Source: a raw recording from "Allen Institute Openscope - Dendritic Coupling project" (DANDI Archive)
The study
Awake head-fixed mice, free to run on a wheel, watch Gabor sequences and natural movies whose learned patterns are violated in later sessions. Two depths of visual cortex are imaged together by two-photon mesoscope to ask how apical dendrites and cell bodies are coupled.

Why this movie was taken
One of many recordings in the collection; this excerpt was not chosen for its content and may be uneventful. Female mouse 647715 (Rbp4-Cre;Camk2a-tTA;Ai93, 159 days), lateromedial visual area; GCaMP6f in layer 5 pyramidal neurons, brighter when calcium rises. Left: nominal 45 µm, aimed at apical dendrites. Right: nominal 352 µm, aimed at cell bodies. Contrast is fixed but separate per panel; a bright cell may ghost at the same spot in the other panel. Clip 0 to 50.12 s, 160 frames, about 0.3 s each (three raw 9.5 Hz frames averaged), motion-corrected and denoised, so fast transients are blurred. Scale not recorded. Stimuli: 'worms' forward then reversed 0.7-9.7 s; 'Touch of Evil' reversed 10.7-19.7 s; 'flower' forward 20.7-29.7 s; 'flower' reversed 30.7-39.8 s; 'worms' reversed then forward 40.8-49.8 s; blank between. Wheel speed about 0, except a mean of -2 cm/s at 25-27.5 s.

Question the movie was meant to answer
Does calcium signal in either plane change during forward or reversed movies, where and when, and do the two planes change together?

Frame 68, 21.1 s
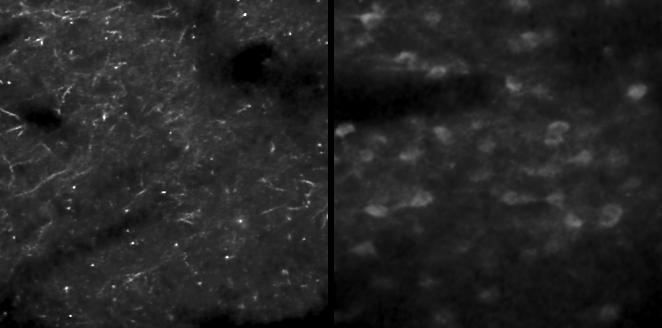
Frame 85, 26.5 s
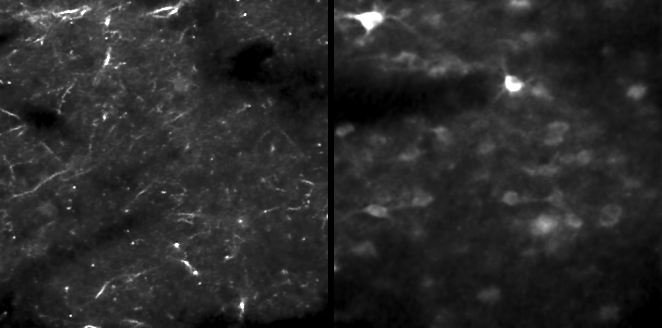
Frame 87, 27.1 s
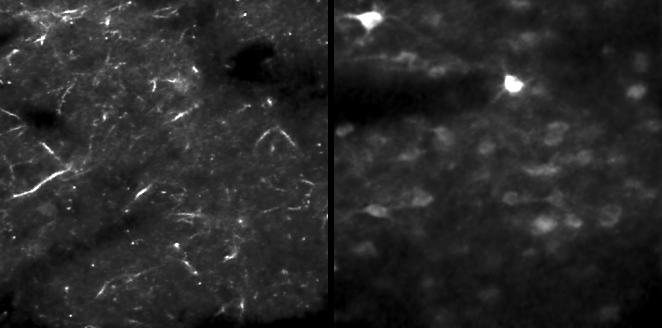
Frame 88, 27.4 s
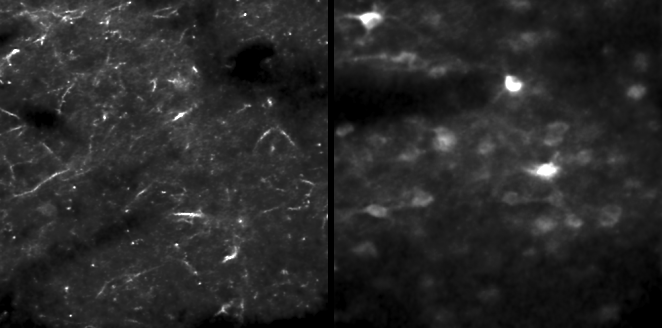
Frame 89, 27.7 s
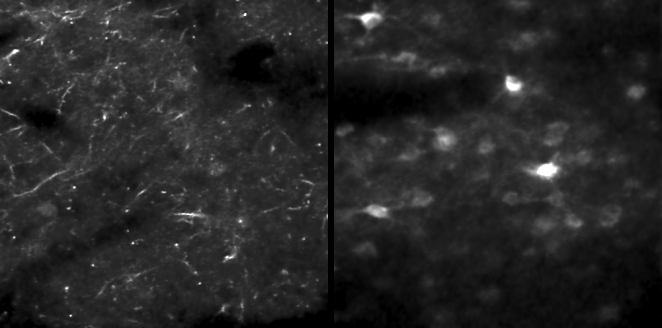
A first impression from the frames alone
Two layer 5 somata respond at mirrored moments of forward and reversed 'flower'. Seen: both somata are bright near 22.4-22.7 s and again at 38.1-38.5 s. The midpoint between film starts and ends (20.7-29.7 and 30.7-39.8 s) pairs these times, with room for a short positive sensor lag. The small soma also shows a weak ring near 25.5 s and from 35.6 s, is indistinct near 29-32 s, and is still visible at 40-41 s, so part of its slower envelope may also be mirrored. Earlier notes report the same timing in a recording three days before. Inference: the pair responds to image content whichever way time runs, which argues against a pure prediction-error signal in these cells. Running is not needed at 38.1 s.

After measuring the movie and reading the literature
Two neurons mark one film moment, either direction
Two nerve cells in a mouse's visual cortex lit up near the same moment of a short film whether it ran forwards or backwards, and did so again in a recording made three days earlier, which suggests that they follow what is on the screen, although very few showings could be checked.

Several tests that this claim needs could not be run: all repeats of each film, undenoised traces, film switch times, eye position and a z-stack. What follows rests on two cells of 48 measured, in one mouse, with four usable film showings.

Both cell bodies, in layer 5 of the lateromedial area, burst near one moment of 'flower' whichever way it plays. They peak 1.7 s after the forward film starts and 7.7 s after the reversed one, which is nearly the same film position, about 1.5 s in with a lag of about 0.2 s. They are therefore not timing the film's onset. Mirrored correlations are 0.96 and 0.90, far above shifted controls, and the two rank first and second of 48 across three film pairings.

Three days earlier, cells at the same positions burst 1.9 s into a forward beginning and at 7.4-7.7 s of the reversed film, and rise by 10 units or less in the other films. The smaller cell's double forward peak recurs.

Some results went the other way. A blind scan for mirrored cells found 5 of 48, no more than shifted films can give (p about 0.17), so nothing is claimed about how common this is. The smaller cell also has an unpaired bump at 34.7 s and a rise during Gabor patterns. Neither cell burst again late in the earlier forward-then-reversed film; whether its beginning was shown again is unknown, and population data did not settle it. Image texture close to the larger cell changes as it bursts, but not farther away, most simply its own glow.

The mirrored slow rings should be dropped. They sit about 3 s after and before the bursts, where pooled transients carry a pedestal that ends near 3.2 s on both sides. It precedes events in all four denoised film recordings but not in the undenoised one, with few events. This is probably a halo of the authors' temporal denoising (inference). Frame averaging and denoising could not have produced the large bursts.

Seen: timing and recurrence. Untested: cause. Image content is the simplest cause; a film-evoked eye movement or arousal is not excluded, though running is. Firing in forward film argues against a pure reversal-error signal in these two cells, but not against modulation by expectation: the larger cell was twice as strong in reverse here and about equal earlier.

The nearest paper opened shows V1 cells with film-locked episodes stable over weeks. What is left as new is mirrored timing in two lateromedial cells. No paper on this dataset was found. I regard it as a modest example of familiar content tuning.

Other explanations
1. Pure response to reversal: about 3%. Both cells fire in forward play on both days (2 of 2). Direction-dependent gain is not excluded: B is 274 reversed against 140 forward here, 93 against 84 earlier; A is weaker reversed on both days (215 against 262, 23 against 38).
2. Film-evoked arousal, pupil change or eye movement: about 7%, untested. Wheel speed is 0 at both times and throughout the earlier recording (metadata), which excludes running only.
3. Focus or in-plane movement: about 3%. Shifts negligible; texture away from the cells unchanged; texture close to B falls, most simply glow from B (inference).
4. Coincidence: about 5% after selection by eye. Crude chance is about 0.001 per cell for three events within +/-0.5 s, but the blind count of mirrored cells is not above chance (p about 0.17).
5. A global luminance or contrast event in the film: not excluded; a version of the content account. Three other ROIs (312,109; 94,198; 217,198) pass the mirrored scan, but two of them also pass the clock-aligned one.
6. Denoiser halo: accounts for the faint rings (about 85%), not for the bursts.

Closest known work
Nearest: PMC8397750 (opened at keywords). Mouse V1 neurons give sparse episodes at precise natural-movie times, stable in time but unstable in gain over weeks. Same: brief film-locked episodes, stable timing and changing size across days. Differs: V1; no returned passage on reversed playback. Left as new: the mirrored timing under reversal in 2 layer 5 LM cells.
PMC8397766 (opened at keywords): drift of movie responses in V1, phase-scrambled controls; no reversed playback in passages returned.
PMC10860604, PMC10192216 (opened at keywords): predecessor project; Gabor and flow violations, not film reversal.
PMC8295255 (opened at keywords): temporal stability of movie coding in rodent areas including LM; no time-reversed playback in passages returned.
PMC11933010 (opened at keywords): superior colliculus movies; names reverse playback as a needed manipulation.
PMC10849505 (opened at keywords): V1 sequence timing and violations. PMC7366664 (opened at keywords): motion responses across areas. PMC10212951 (opened at keywords): monkey response sequences. Context only.

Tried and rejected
- Blind count of mirrored cells: 5 of 48 against clock-aligned 2 of 48, shifted mean 2.3, fraction at or above 0.17; no claim about numbers made. An earlier count of 13 of 48 was inflated by slow baselines and halos. Of 19 ROIs active in forward 'flower', 6 were mirrored and 4 clearly not.
- How switched films are built: apparent mirror centres varied and often lay at the search edge, also in unswitched control films.
- Second half of the switched 'flower' against three constructions: palindrome 0.154, unswitched 0.112, in-place reversal -0.083 against this recording, palindrome and in-place -0.049 and -0.022 against the same-day reversed film; inconclusive.
- Day-to-day population match of the reversed film: 0.114 against a shuffled 95th percentile of 0.111, borderline; registration only good to about 1 px.
- Other mouse: of six cells active in both full 'flower' films, three had r of at least 0.5 and three were near 0.
- Left-panel ghost at A and B: r 0.58 and 0.65 but few raw units; crosstalk and dendritic signal not separated.
- The excerpts are authors' denoised, motion-corrected data averaged over 3 frames and shown with one fixed contrast. This could create the slow rings and blurs timing to about 0.3 s; it could not create bursts of 140-270 units 15 s apart. Choosing 50 s excerpts leaves one showing of each kind, so reliability is unknown.

